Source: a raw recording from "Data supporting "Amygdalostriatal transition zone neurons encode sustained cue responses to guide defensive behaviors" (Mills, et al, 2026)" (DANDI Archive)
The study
The authors record from the amygdalostriatal transition zone (ASt), between the amygdala and the tail of the striatum, in freely moving mice during Pavlovian discrimination or contextual fear conditioning. They ask how its neurons represent threat and reward cues and how this relates to defensive behaviour.

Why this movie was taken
It is one of many Miniscope sessions, not chosen for its content. Male Drd2-Cre mouse J895 is in the fear-conditioned context on day 4; other sessions show the control context or other mice. A calcium indicator (not named) in Drd2-expressing neurons brightens with activity. Left: one-photon fluorescence, mostly out-of-focus glow. Right: local change from each pixel's baseline (30th percentile in this clip), smoothed, with diffuse background subtracted; active cells appear as bright spots, and paired light and dark edges are residual motion. The 178 frames span 0 to 59.57 s, about 0.34 s apart, each averaging 5 raw frames, so fast changes are blurred. The clip starts 305 s into the session. The movie is motion-corrected by the authors, cropped and enlarged; bleaching is not corrected. No stimuli are logged, the mouse's behaviour is not shown, and scale is not recorded.

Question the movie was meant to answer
Which Drd2 neurons, if any, change activity in the conditioned context, when, and for how long?

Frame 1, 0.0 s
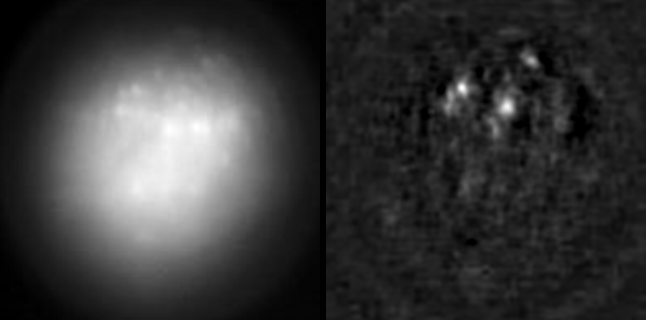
The Drd2 neurons filmed here sit in the amygdalostriatal transition zone, a striatum-like strip beside the amygdala. In striatum generally, most Drd2 cells are GABAergic spiny projection neurons of the indirect-pathway type, held near a hyperpolarized resting potential until convergent glutamatergic input from cortex, thalamus or amygdala drives them to fire. Spiking opens voltage-gated calcium channels, and the indicator reports the calcium rise, which outlasts the spikes. Dopamine acting on Gi-coupled D2 receptors normally lowers their excitability. The mouse is back in the conditioned context, so the recording asks which of these cells are recruited there, and for how long; without logged behaviour, no event can be tied to freezing or movement.

At this moment activity is sparse. Two compact, probably soma-sized sites are well above their own baselines, with a weaker one nearer the edge of the field and fainter patches beside the two strong ones, perhaps dimmer neighbours or neuropil. Most of the field shows no clear elevation, although its diffuse glow could hide deeper cells. The edge site lies against a dark flank, so residual motion may contribute there. The clip opens 305 s into the session, so these calcium rises began before the first frame, and their onset is unknown.

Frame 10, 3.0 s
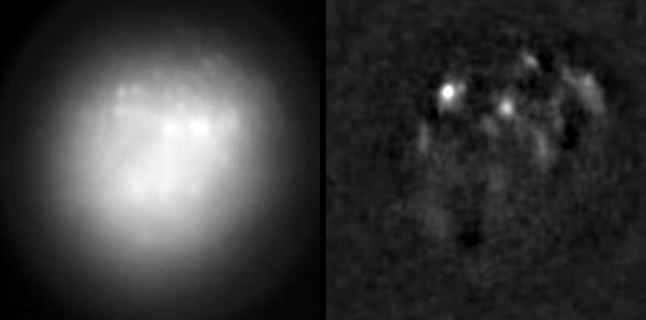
Activity is passing from one Drd2 neuron to its close neighbour. The cell that was bright at the start dims to about half by 2 s and is faint by 3 s, while the faint patch beside it climbs steadily, matches it near 1 s and is the strongest site by 2 s, staying high to 3 s. Both hold their positions as their brightness trades, so these are probably two cells rather than one shifting; the patch I called a dimmer neighbour or neuropil now looks like a neuron in its own right.

A rise this gradual suggests calcium building up over repeated spikes, probably under sustained excitatory input. The fading cell has probably slowed or stopped firing while its calcium is pumped out. Lateral inhibition between spiny neurons could contribute, but separate inputs would look the same.

The more central neuron stays bright until about 1.3 s, then partly declines, its faint companion fading with it. Broad, elongated brightening near the field edge borders dark areas, so residual motion or out-of-focus signal is likelier than newly active cells.

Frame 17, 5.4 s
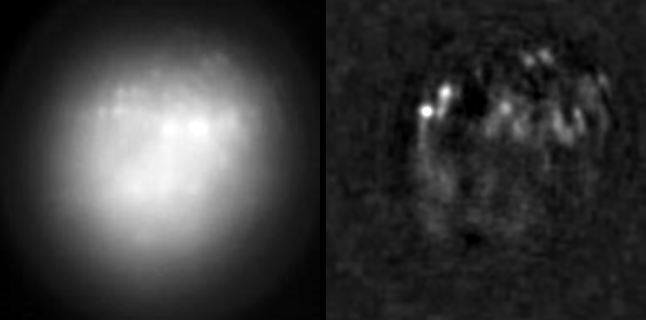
A third Drd2 neuron in this small cluster is now recruited as the previous leader declines. The new cell lies just beyond that pair on the side toward the field edge; it is barely detectable at 3.7 s, clear at 4.0 s, strong by 4.7 s and the brightest site at 5.4 s. It stays compact and in place, and a matching spot emerges in the fluorescence itself, so a real calcium rise is likely. A climb over about 1 to 1.5 s suggests a burst or train of spikes rather than one spike.

The earlier leader dims from about 4.0 s but remains elevated, so the two cells' activity overlaps. Staggered excitatory inputs would explain this as well as local inhibition would. A streak lengthening below it could be a dendrite, another cell or motion.

The central neuron keeps declining. Near the opposite edge, one spot gains a close partner, possibly a cell, but the elongated bands with dark gaps there suggest tissue movement.

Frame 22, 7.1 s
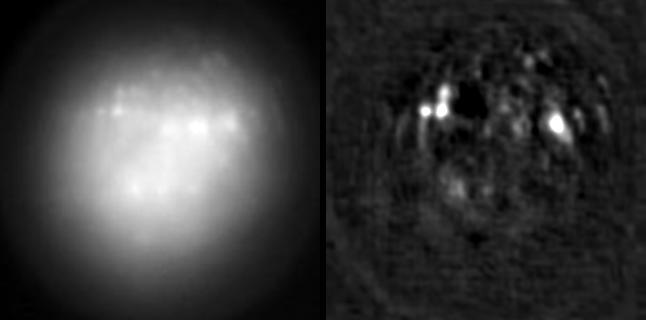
Two Drd2 neurons on opposite sides of the field are recruited almost together, so shared excitatory input is possible, though one coincidence cannot separate it from independent drive. In the cluster, a fourth neuron, lying between the two bright ones, rises from about 5.7 s and is very bright by 6.7 s. It is not the cell that was bright at the start: that cell's position, on the other side of the earlier leader, is now a dark patch. Far across the field, another neuron emerges between 5.7 and 6.1 s and is intense from 6.7 s. Spots strengthen in the fluorescence itself at both places, supporting real calcium rises, probably from repeated firing. The third cell stays high, so three neighbours are now active at once; this overlap weakens the idea of a strict handoff through lateral inhibition.

The dark patch is partly the opening neuron's calcium still falling, below a baseline that its own activity probably raised, although tissue shift may widen it.

I leaned toward tissue movement for the bands opposite, but one contains this neuron; its tapering flank could be dendrite or a neighbour. Central activity weakens, while a fainter, deeper-looking patch sharpens. Curved ripples suggest motion or a focus shift contributes there.

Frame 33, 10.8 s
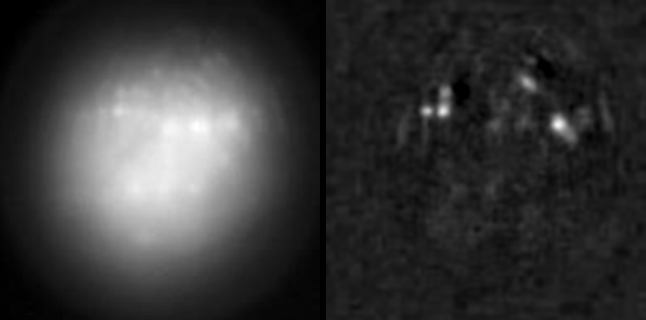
The Drd2 neurons recruited just before are now winding down, while at least one more probable cell joins. The three bright cluster neurons decline on overlapping but separate schedules: the earlier leader has been fading since about 3 s, the third neuron since about 6 s and the fourth since about 7 s, yet all remain above baseline at 10.8 s. The neuron across the field also fades from about 7 s but stays the brightest site. The last three each take roughly 3 to 4 s to lose half their signal, which suggests waning firing plus calcium clearance and indicator decay, rather than an abrupt silencing. Their different starting points argue against one withdrawn input as the whole cause. The ripples shrink too, so a settling focus may contribute.

A new compact site, slightly elongated, appears near 8.4 s, strengthens by 9.4 s and persists. It coexists with the fainter spot beside it, so that spot has not simply shifted; a nearby dark patch keeps some motion contribution possible. The far neuron's flank weakens, then stands out again as the cell body dims, which favours a neighbouring cell or a separately active dendrite. The deeper patch fades by about 10 s.

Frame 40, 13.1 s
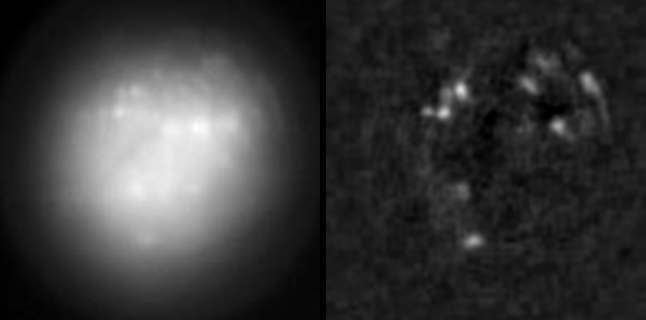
The Drd2 neuron that opened the clip is firing again, and at least one more is probably being recruited, while the earlier set keeps winding down. The dark patch beside the cluster vanishes between 11.4 and 12.1 s, and a compact bright cell appears in the same place by 12.5 s and leads the cluster by 13.1 s, with a matching spot in the fluorescence. The place is also that of the cell bright at 0 s, so this is most likely one neuron in a second bout. Its signal fell smoothly from the start until about 11 s, so the dark patch I treated as a focus effect was mainly this cell in its quiet trough: a cell active for much of the clip has a raised baseline and looks dark when silent. Nothing here requires active suppression. Fresh excitatory drive or relief from inhibition could restart it.

Far from the cluster, in a region quiet until now, a neuron climbs from about 11.1 s to a strong level by 12.5 s; a weaker probable cell follows from about 12.5 s. These staggered onsets argue against one synchronous input.

The far neuron and the third cluster cell dim further. A bright site near the edge carries a curved tail, and new dark areas spread, so motion probably contributes there.

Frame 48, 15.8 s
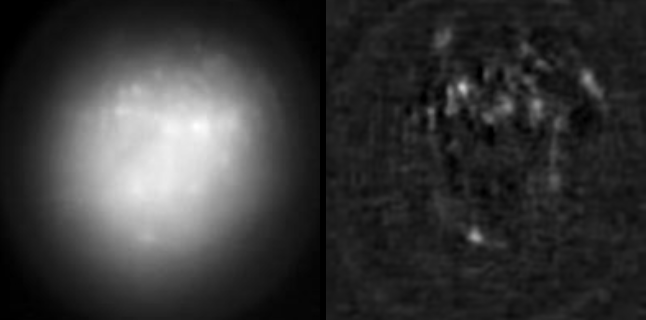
The cluster's lead neuron and the isolated neuron far from it stay active through what is probably a brain-tissue shift. From about 14.1 s, light-dark ripples spread through the cluster and centre, hold a similar pattern to 14.8 s, then change and ease by 15.5 s. The mouse may have moved, but its behaviour is not shown. Both neurons stay compact and bright throughout, which fits continued firing or slow calcium clearance; the cluster leader dims by 15.5 s.

The bright cell on the side of the field opposite the cluster, already fading since about 7 s, drops faster as the shift begins and is weak by 14.1 s. The other fading cluster cells dim abruptly at the same moment, so the tissue shift probably exaggerates a decline that was already under way. The weaker cell recruited at about 12.5 s is lost as the ripples begin, so its silencing is uncertain.

A faint site beyond the cluster, toward the edge, strengthens and persists, possibly another cell. Two central patches appear by 15.5 s among residual ripples; recruitment there is unproven unless they outlast the motion.

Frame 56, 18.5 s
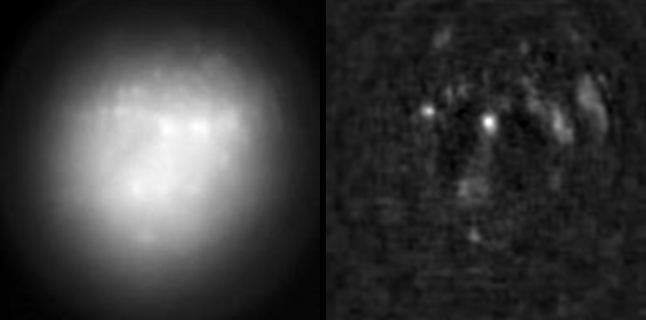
A central Drd2 neuron is now strongly recruited, which settles part of my doubt about the central patches. One of those patches resolves into two neighbouring parts. The weaker part brightens sharply between 16.2 and 16.8 s, then stays compact, fixed and intense through 18.5 s. Its neighbour, which lies where the central neuron of the opening seconds was, fades after about 17 s. A matching spot sharpens in the fluorescence and the brightness outlasts most of the ripples, so repeated firing under sustained excitatory drive is likely. The second central patch fades, so its recruitment remains unproven.

The cluster leader and the distant neuron both dim, consistent with reduced firing and calcium clearance. At the cluster's end, a compact site appears by 18.2 s and strengthens by 18.5 s, exactly where the third cluster neuron was active at 4 to 13 s. That neuron is probably restarting, although ripples there earlier call for caution.

A diffuse patch deeper in the field and an elongated one toward the opposite side also rise by 16.8 s and persist. Shared input could explain this timing, but their broad shapes leave a focus shift or out-of-focus neuropil possible.

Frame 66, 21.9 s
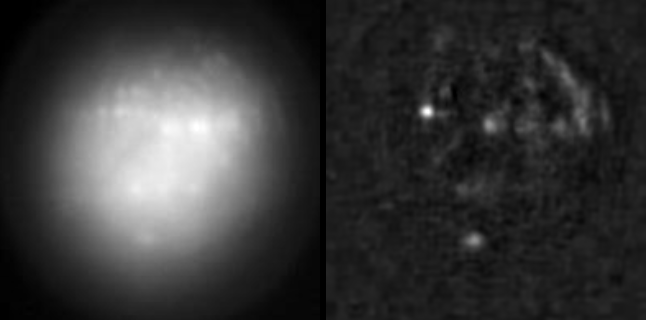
The third cluster neuron is now firmly in a second bout as the central neuron winds down. The site I took for its restart rises sharply by 19.2 s, peaks near 20 s and stays compact, fixed and bright to 21.9 s, so repeated firing is likely. The central neuron declines gradually from 18.5 s, consistent with slower firing and calcium clearance; a flank at 20.9 to 21.2 s, gone by 21.9 s, could be a dendrite, a neighbour or motion.

The distant neuron, fading before, is re-recruited: it dips at 19.2 s, recovers from 19.5 s, is clearly brighter by 20.2 s and eases by 21.9 s. A second bout of excitatory input would explain this.

The deeper patch fades after about 20 s. The elongated patch opposite the cluster condenses into a rounder spot by 20.9 s, then weakens, so a cell may lie within it. A thin arc forms along the field edge at the same time, so a tissue or focus shift is likelier there than new activity.

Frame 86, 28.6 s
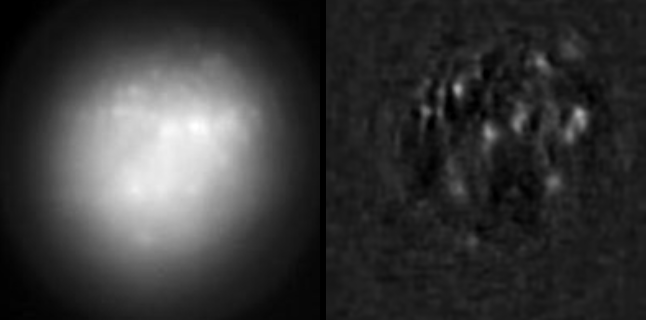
The cluster and distant Drd2 neurons active earlier wind down over several seconds, then the opening cluster neuron restarts again. The third cluster neuron fades steadily from 21.9 s to a faint spot by 27.6 s, and the distant neuron is nearly gone by 26.3 s. Declines this slow suggest firing that tapers while calcium is cleared.

Within the cluster, a dark patch grows from 22.9 s, stays to 26.3 s, and is replaced by a compact bright cell in the same place by 27.6 s, with a matching fluorescence spot. This is the neuron seen at the start and near 13 s, now in a weaker third bout. Its signal slides down continuously from about 14 s, so the dark patch reads as a quiet trough after a slow decline rather than an abrupt pause, and renewed drive ends it.

The central neuron almost disappears by 26.3 s. A spot appears nearby by 28.6 s, displaced by more than the tissue has shifted, so it is probably a neighbouring cell. Several other patches rise at 27.6 to 28.6 s as dark gaps and ripples spread, so tissue or focus shift may explain part of this apparent shared recruitment. The edge arc fades, leaving a streak beside a dark flank that remains ambiguous.

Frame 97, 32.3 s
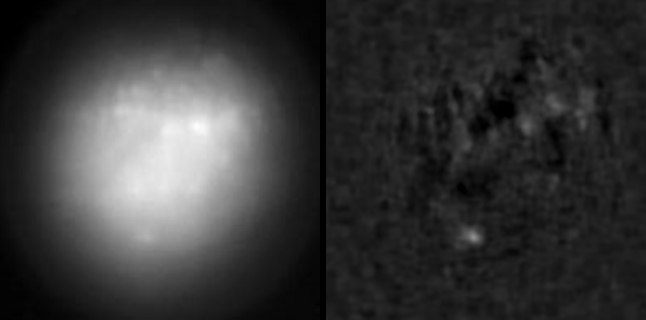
Much of the apparent co-recruitment at 28.6 s now looks real, but it is short-lived. As the ripples ease by about 30 s, several Drd2 neurons stay compact and raised, including one between two others that separates clearly by 30.0 to 30.3 s. They then fade on different schedules. One neighbour brightens and leads the group at 31.0 to 31.6 s while the others decline, so these cells probably receive partly separate drive, with calcium clearance shaping each decay.

By 32.3 s most of that activity has collapsed, while an isolated neuron far from the group, probably the distant cell seen earlier, climbs from barely detectable at 31.6 s to the brightest site. A matching fluorescence spot supports a fresh bout of firing, and its timing argues against a field-wide drop in drive.

Large dark patches open over the same 0.7 s. Pauses below baseline are possible, but this is quicker than the earlier declines and streaks return nearby, so tissue or focus shift probably contributes.

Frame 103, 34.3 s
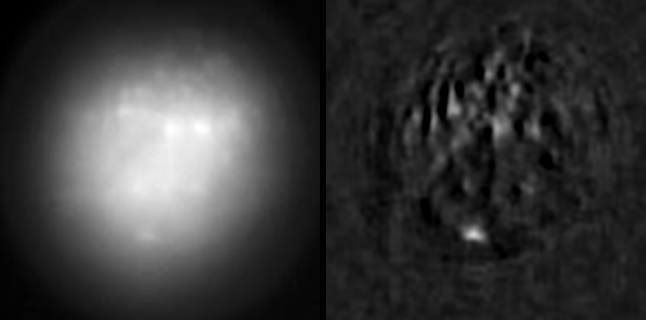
The isolated Drd2 neuron is in a sustained bout, still climbing after 32.3 s and reaching a high level by about 33.7 to 34.3 s. It stays compact and almost fixed, so repeated firing under continued excitatory drive, with calcium accumulating faster than it is cleared, is the likeliest cause. A small change in its outline may be tissue shift.

Among the group that had collapsed, one neuron is probably being recruited: a site next to a moderately raised neighbour emerges from about 33.7 s and strengthens to 34.3 s, with its fluorescence spot clearly brighter too.

The large dark patches fill in between 33.0 and 33.7 s as fine light-dark ripples build up around them. That favours a tissue or focus shift over a shared pause in firing, though a pause ending is not excluded. A wedge-shaped site between dark bands also brightens, but its flanks grow with it, so motion could explain it.

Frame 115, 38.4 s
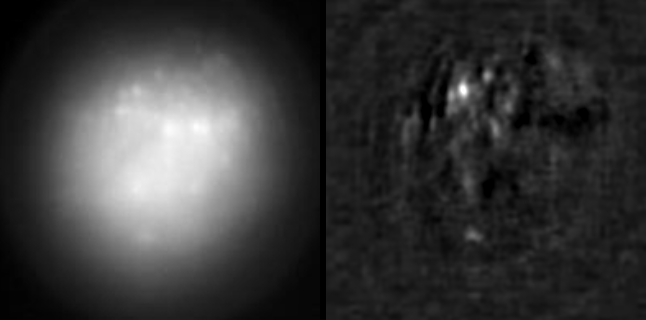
The cluster's opening Drd2 neuron is abruptly recruited for a fourth time as two other bouts wind down. Beside the wedge-shaped site, it becomes visible by 37.7 s and is the brightest site at 38.4 s, with a matching fluorescence spot, so a burst of spikes is likely. Its position matches the cell bright at 0, 13 and 28 s, so one neuron is returning every 11 to 14 s. It appears almost exactly where a dark flank persisted through 37.0 s; I ascribed that flank to motion, but it was at least partly this cell between bouts, its calcium having run down below a baseline raised by its own activity. Renewed excitation or release from inhibition would both fit.

The recruited central neuron strengthens together with its neighbour, peaks around 35.7 to 36.3 s, and both decline, which suggests shared drive or local scatter of one signal. The isolated neuron fades steadily over the whole 4 s, consistent with tapering firing and calcium clearance.

A broad dark band opens from 37.0 s beneath a diffuse brightening, more like a focus shift or blood-flow change than paused cells. The faint line seen from 36.3 to 37.7 s could be a vessel edge or a neurite.

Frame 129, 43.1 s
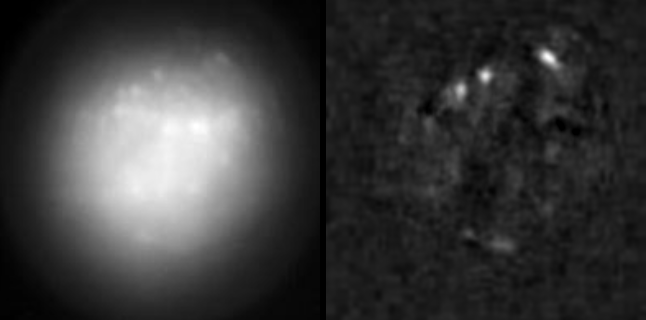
The Drd2 neuron recruited at 38.4 s peaks near 39.0 s and then winds down slowly, while two more neurons join it one after the other. It stays compact and fixed to 43.1 s, long after the ripples ease at about 40.7 s, so its recruitment is real. The neighbouring wedge fades with the ripples, favouring motion there. The slow decline suggests tapering firing with calcium clearance.

Near the field edge, an elongated neuron emerges by 39.0 s, dims slightly, then climbs from 41.4 s to lead at 42.4 s. Weak early drive followed by a stronger spike train would explain these two steps. Between these two, a site that had faded by 40.7 s returns at 42.4 s and is strong by 43.1 s. All three have matching fluorescence spots, and their overlap and staggered rises fit partly separate inputs.

The isolated neuron nearly vanishes by 41.4 s; an elongated patch then appears beside it, perhaps another cell, a neurite or a tissue shift. The broad dark band breaks up, supporting a transient focus or blood-flow change.

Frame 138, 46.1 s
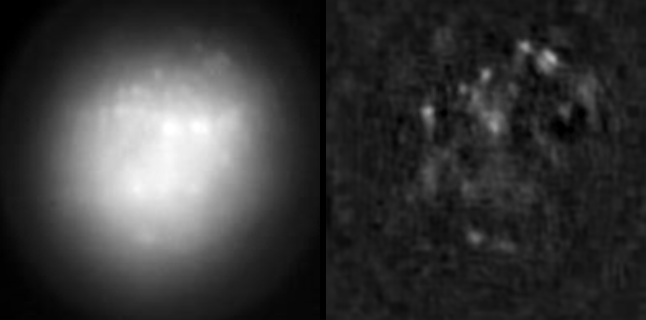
The three Drd2 neurons active at 43.1 s are winding down on separate schedules while others are recruited. The cell farthest from the elongated neuron, which peaked first, is the faintest of the three by 46.1 s, and the middle one, which peaked after 43 s, has also lost more than half its signal, consistent with tapering firing and calcium clearance. The elongated neuron dims and broadens as a compact site emerges beside it from about 44.4 s, clear by 45.8 s. This is probably another cell, though dark gaps between them leave motion possible.

At the cluster's far end, a dark patch clears by about 44.1 s and a site there brightens sharply by 45.1 s, then persists. It sits where the third cluster neuron fired near 6 and 20 s, so this is probably its third, weaker bout. Its signal had drifted down for some 20 s beforehand, so the dark patch was a long quiet stretch rather than a brief pause. Its tail could be dendrite.

A dark region deepens centrally until about 45 s, then gives way to a diffuse patch with a brighter core by 46.1 s. A fluorescence spot there strengthens too, so a neuron resuming firing is plausible, but the broad shape also fits a focus shift. The probable isolated neuron returns by 45.1 s as the elongated patch fades; both coexist, favouring separate sources.

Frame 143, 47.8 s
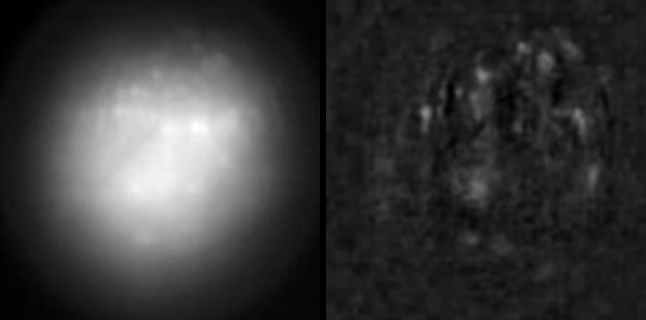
The central brightening ends quickly while other Drd2 neurons taper more slowly. Its core dims from 46.4 s and is almost gone by 47.1 s, and its fluorescence spot weakens too. The whole rise and fall lasts under 2 s at half height, against 3 to 5 s for most bouts here, and its diffuse surround rises and falls with it. A brief burst that soon cleared is possible, but a short focus shift or out-of-focus glow fits at least as well; a nearby dark patch fills in over the same interval.

The elongated neuron near the edge and its compact partner dim gradually, and the isolated neuron fades, all consistent with waning spikes. The tailed cell at the cluster's far end, the third cluster neuron, stays compact and raised despite dark bands opening beside it from 47.1 s, which suggests continued drive or slow calcium clearance through tissue movement.

A broad deeper patch rises from about 47.1 s, but the fluorescence spot there blurs rather than sharpens, favouring out-of-focus signal. A curved streak and an edge patch, clear by 47.8 s, appear as ripples grow, so new recruitment there is unproven.

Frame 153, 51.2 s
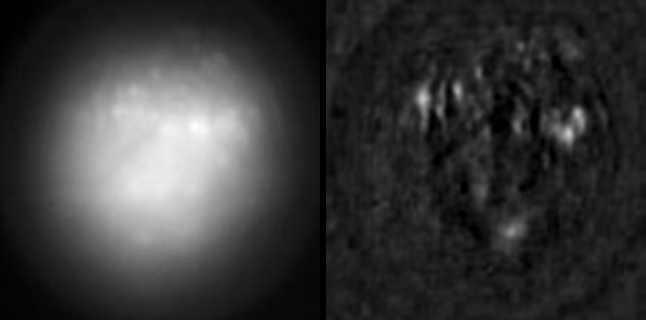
Two adjacent Drd2 neurons are now recruited one after the other. The curved streak I left unproven at 47.8 s was probably the first beginning to fire: it becomes compact by 48.5 s, peaks near 49.5 s and declines, while its neighbour rises from about 50.1 s and leads by 51.2 s. Both are visible at once and fluorescence strengthens locally, so two cells with staggered excitatory drive are likelier than one shifting. The edge patch fades by 49.5 s, so its recruitment remains unsupported.

In the cluster, the tailed cell weakens until 49.5 s, then an elongated site brightens slightly displaced from it, peaking near 50.8 s. The displacement exceeds the tissue shift, so this is probably another cell, although alternating dark bands distort its shape. The opening neuron's place is brightening again by 51.2 s, the likely start of a fifth bout. Deeper, the diffuse patch narrows and fades as a separate patch condenses from 50.1 s, perhaps an out-of-focus neuron.

A central dark patch deepens to 50.5 s, then partly fills. A thin dark line joins it, suggesting a vessel darkening through blood-volume change or a focus shift, although a paused neuron could contribute to the patch.

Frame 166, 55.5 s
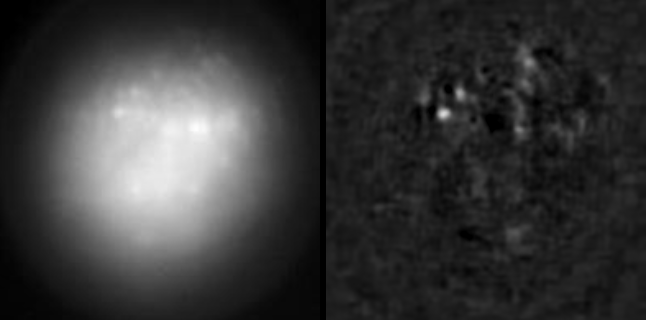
Two Drd2 neurons of the cluster restart almost together. The opening neuron, already brightening at 51.2 s, is intense by 51.8 s, peaks around 52.5 s and dims steadily: its fifth bout. The fourth cluster neuron, last strongly active near 7 s, appears between it and the elongated site at 51.8 s, peaks about half a second later, leads by 53.2 s and remains brightest at 55.5 s. Both stay compact and fixed as ripples change, and a fluorescence spot sharpens at the second, so real spike trains are likely. Partly shared drive is possible, but the opening neuron has fired four times without this partner joining so strongly, so any shared input is not fixed. The elongated site fades between dark flanks, so motion remains possible there.

The adjacent pair across the field winds down over about 3 s, consistent with tapering firing and calcium clearance. The deeper patch fades similarly in place, supporting an out-of-focus neuron.

The central dark patch darkens again with ripples at 54.2 s and outlasts its thin line, weakening my vessel explanation; paused cells or a focus shift remain possible. A streaky brightening toward the edge at 55.5 s is too new and motion-flanked to call recruitment.

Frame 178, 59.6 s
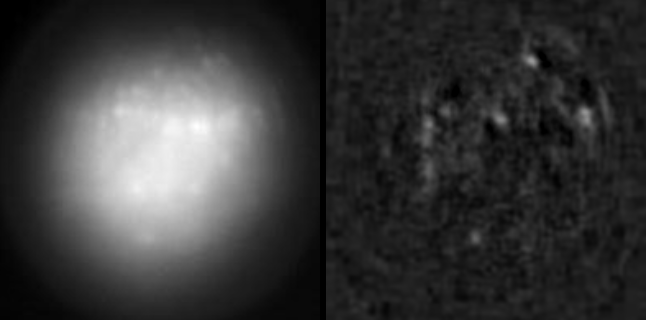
Drd2 neurons are still restarting one after another as the clip ends. The streaky brightening I left unproven at 55.5 s was probably a real bout: its core becomes compact by 56.2 s, peaks near 56.9 s and stays raised to 59.6 s, outlasting the ripples, although a dark flank leaves some motion contribution. It lies where the weak edge site was at 0 s. Meanwhile the cluster pair fades, the longer-lasting cell only a faint spot by 58.9 s, consistent with tapering firing and calcium clearance.

Near the edge, the neuron that peaked near 49.5 s rises again through the ripples from 57.6 s, peaks near 58.9 s and then eases. The central dark patch shrinks, deepens again with the ripples, and by 58.9 s a compact bright site stands beside it. The dark place itself does not rise above baseline, so this is not a paused cell restarting there; a neighbouring neuron or a bright-dark pair from tissue shift fits better.

A deeper spot at 59.6 s lies where the isolated neuron sat and has been climbing for about a second, so that cell is probably restarting too. Across this minute, recruitment comes mostly as staggered, seconds-long bouts, but without behaviour none can be tied to threat.

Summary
In striatum generally, Drd2 spiny neurons rest hyperpolarized and fire when excitatory inputs converge. The resulting calcium rise outlasts the spikes. Here, Drd2 neurons in the amygdalostriatal transition zone were active in small, changing subsets, in bouts lasting several seconds, and the same cells often came back. From 0 to 10 s, activity passed among four neighbouring cluster neurons, three of them overlapping near 7 s when a cell across the field joined. At about 12.5 s the cluster neuron that opened the clip restarted and a distant, isolated neuron became active. A central neuron followed at 16.8 s, and the third cluster neuron restarted at 19 s. Activity waned by 26 s, several sites rose within about 2 s of each other from 27 s, then most collapsed by 32.3 s as the isolated neuron restarted. Staggered bouts, many from cells already seen, continued to the end. Rises usually took about 1 s and signals fell by half in about 3 s. Single-spike GCaMP6s signals in sensory neurons decay with a time constant near 0.7 s (PMC5898788); the indicator here is unnamed, but declines this slow fit spike trains with tapering firing. Tissue movement repeatedly blurred this picture.

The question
The movie answers this partly. Several Drd2 neurons do change activity while the mouse is in the conditioned context. The clearest are the opening cluster neuron (peaks near 0, 14, 28, 39 and 52 s), the third cluster neuron (6, 20 and 45 s), the fourth (7 and 53 s), the neuron across the field (7 s), the central neuron (18 s) and the isolated neuron (14, 21 and 34 s). Bouts typically last about 3 to 5 s at half height. The 13.1 s frame shows cluster and isolated cells together; 46.1 s and 59.6 s show different active sets. Exact counts and some onsets are uncertain, especially near ripples at 14 to 15, 28, 34 to 40, 47 to 54 and 58 s. A one-minute clip of this mouse in the control context also shows compact sites in seconds-long bouts, so such activity is not unique to the conditioned context. One clip each, without behaviour, cannot show whether its amount or membership depends on threat.

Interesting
1. One cluster neuron fires five bouts at intervals of 11 to 14 s, and the third cluster neuron peaks about 6 s after two of them. Recurring input, perhaps linked to a repeated behaviour, could drive this. I am fairly sure it is one cell, because its position holds within the tissue shift; five bouts do not prove a rhythm, and the 6 s lag may be chance. Analyse the whole session against video.

2. Several sites look dark before brightening, most clearly in the opening neuron (before 12, 27 and 38 s) and the third cluster neuron (before 45 s). Their signals slide down smoothly for 10 to 20 s beforehand, so the darkness is mainly a quiet trough below a baseline raised by the cell's own activity; an active pause is not needed. I am fairly confident for these two cells and unsure about the central dark patch after 49 s. Use cell-by-cell extraction with a calcium-independent reference channel.

3. Neighbours sometimes rise nearly together, as the opening and fourth cluster neurons do at 52 s, yet each also fires without the other. In sparsely labelled striatum, distinct subsets engage moment by moment with low pairwise correlations that do not depend on distance (PMC11057506). Partly shared, changing input could explain both; lateral inhibition cannot be judged here. Compare distance-dependent correlations with shuffled traces after removing scatter, and test paired connections in slices.

